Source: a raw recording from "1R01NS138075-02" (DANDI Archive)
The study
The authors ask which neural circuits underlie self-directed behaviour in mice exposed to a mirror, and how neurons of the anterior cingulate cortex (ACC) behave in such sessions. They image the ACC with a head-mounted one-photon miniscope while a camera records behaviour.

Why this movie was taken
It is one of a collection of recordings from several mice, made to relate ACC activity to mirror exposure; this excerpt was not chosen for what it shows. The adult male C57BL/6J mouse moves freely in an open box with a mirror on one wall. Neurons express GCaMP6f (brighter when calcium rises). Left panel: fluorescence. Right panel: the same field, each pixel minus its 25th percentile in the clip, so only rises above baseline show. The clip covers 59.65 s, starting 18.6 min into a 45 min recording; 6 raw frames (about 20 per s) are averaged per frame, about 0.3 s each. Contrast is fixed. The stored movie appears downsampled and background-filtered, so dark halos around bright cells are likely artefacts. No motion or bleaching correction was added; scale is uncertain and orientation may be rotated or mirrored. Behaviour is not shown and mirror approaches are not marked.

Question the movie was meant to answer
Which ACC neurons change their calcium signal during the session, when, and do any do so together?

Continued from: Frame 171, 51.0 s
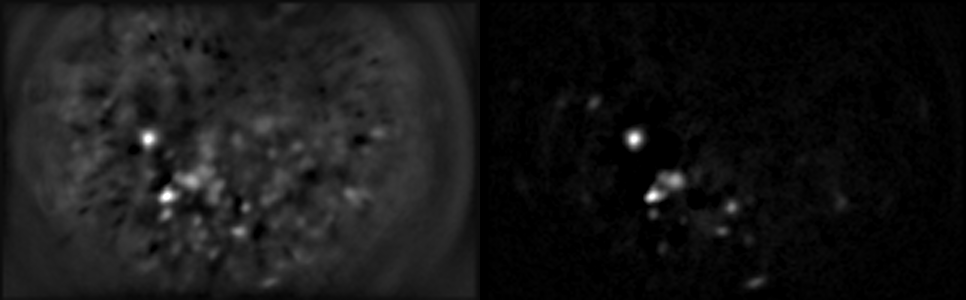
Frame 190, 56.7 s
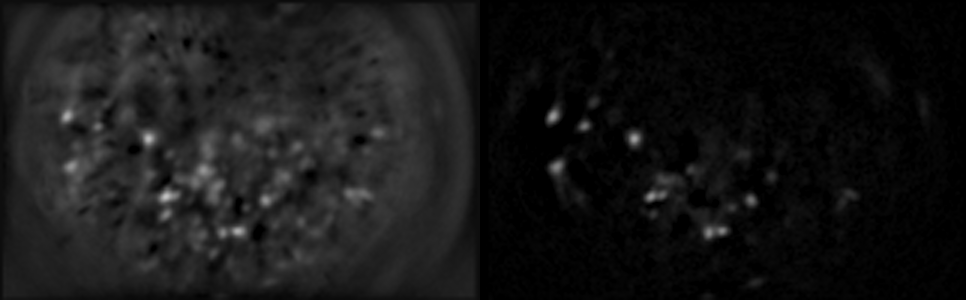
ACC activity leaves the few strongly driven inner neurons and spreads again to the outer flank and lower centre. The round neuron peaks near 52.2 s, then dims steadily to 56.7 s, as does the broad neighbouring signal from about 51.9 s; firing is probably waning while calcium clears. Just below that signal, two touching somata alternate: one brightens by 52.8 s and becomes the stronger by about 54 s, its partner recovers to lead at 55.2 s, and both then fade. They are therefore separately active.

At 51.9 s, an upper flank neuron, a central neuron and one below the touching pair brighten together across the field, then decline at different rates. A brief shared input is possible, but three cells coinciding once is no more than chance would give. The central cell hands over to its outward neighbour by 54.0 s, as a lower cell rises; that cell's touching partner is prominent by 56.7 s.

By 54.9 s, a flank soma with a thin process and its inward neighbour light up. A second outer soma with branching extensions follows at 56.7 s, as the first process fades. These are probably dendrites, but faint opposite-flank streaks keep tilt or focus change possible.

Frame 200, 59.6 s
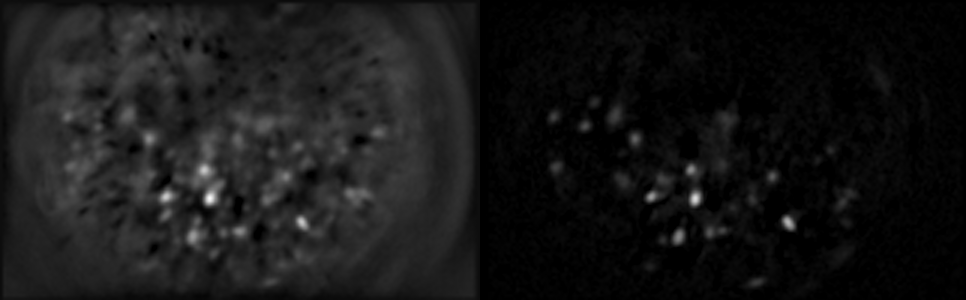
ACC activity moves off the outer flank and into a newly recruited central and lower set. Of the two outer flank somata, one fades throughout and the other peaks at 57.3 s before fading; that second soma loses its branching extensions by 57.3 s, while still at its brightest, again consistent with a dendrite whose calcium rises and clears sooner. Of a touching pair beside the central group, one neuron climbs to about 58.2 s as its partner dims, so they are separately active.

A central neuron, a lower one and a distant lower-flank one strengthen from about 58.8 s, although the lower cell was already faintly active at 57.3 s. The central and lower-flank cells keep climbing to 59.6 s, whereas a mid-field cell and one at the lower margin peak near 58.8 s and fade. Shared input could trigger this, but fine streaks around the lower cell allow for slight movement. A diffuse central haze is probably neuropil or out-of-focus cells.

Transients are as large at the end as at the start, which argues against bleaching dominating, even though fewer neurons are now active than in the first half. Across the clip, brief co-activations recur, but no fixed ensemble is established.

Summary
ACC neurons combine inputs from many regions. When they fire, calcium enters and GCaMP6f brightens, then dims as calcium is cleared; here the half-decay is about 1.8 s. A small, changing minority of neurons is active while most of the field stays near baseline. The densest activity is in a central cluster, but its leaders change. Several signals that seem to be one long-lasting cell are touching neurons taking turns (2-6 and 46-49 s). At least five ramp up over 10.2-11.4 s and then diverge, and neighbours hand over the strongest signal around 26 s and again around 39 s. Activity also reaches scattered flank neurons, some with thin processes (12-14, 42-43 and 55-57 s), then returns to central and lower cells by 59.6 s. Slow climbs of about three seconds probably reflect repeated bursts. Recruitment thins over the minute: about 18 cells are active at once in the first 20 s and about 11 in the last 20 s, with the fewest near 41.7 s. Individual transients stay equally large, so fewer neurons firing explains this better than bleaching.

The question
Partly. The movie shows which visible somata change and when: the central and lower cells (0, 12.0, 25.2, 39.6 s), the isolated far cell (0 s), and flank neurons (12.0, 59.6 s). Several rise together across gaps. Around 11, 19 and 29 s, seven or eight cells start within a second, against three or four on average, but somewhere in a minute independent cells would produce moments as busy as any seen here. The three-cell match at 51.9 s is ordinary. Some shared drive is therefore possible but not demonstrated, and no stable ensemble is shown. Sideways movement stays under a tenth of a soma width, without sudden blurring, so it explains little; depth changes and light mixing still limit faint or touching cells, and subtracting the 25th percentile hides a cell's steady activity. With no behaviour or mirror approaches marked, nothing here links activity, or its thinning, to the mirror.

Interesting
1. Flank and mid-field processes often brighten slightly before their somata and fade 0.6-1.5 s sooner (13.5, 17.1, 22.2, 35.7 s). Thin dendrites may load and clear calcium faster; in cultured hippocampal neurons dendritic calcium rises faster but smaller than somatic calcium (PMC9795003). The process may also fall below detection or leave focus. Moderately sure they are neurites, unsure of the cause. Two-photon imaging of sparsely labelled cells, with a static red marker for focus, would test this.

2. Close neighbours trade activity (24-26, 38-39 s). The fading cells decay at the usual rate, so ordinary calcium clearance is enough; inhibition or different inputs remain possible. A bright cell's filter halo lowers its surroundings by only about 5% of its own rise, too little to explain the large drops. Low confidence in inhibition. Source extraction from unfiltered data, then silencing interneurons, would test this.

3. Neurons that start together stop at different times (10.2-14.4, 23.7-25.2, 29.1-30.6 s). A common input may set onset while each cell's own inputs or excitability set duration. Moderately sure of the pattern, less of the cause. Spike inference with time-shuffled controls across the whole session, then imaging or silencing candidate inputs, would test this.

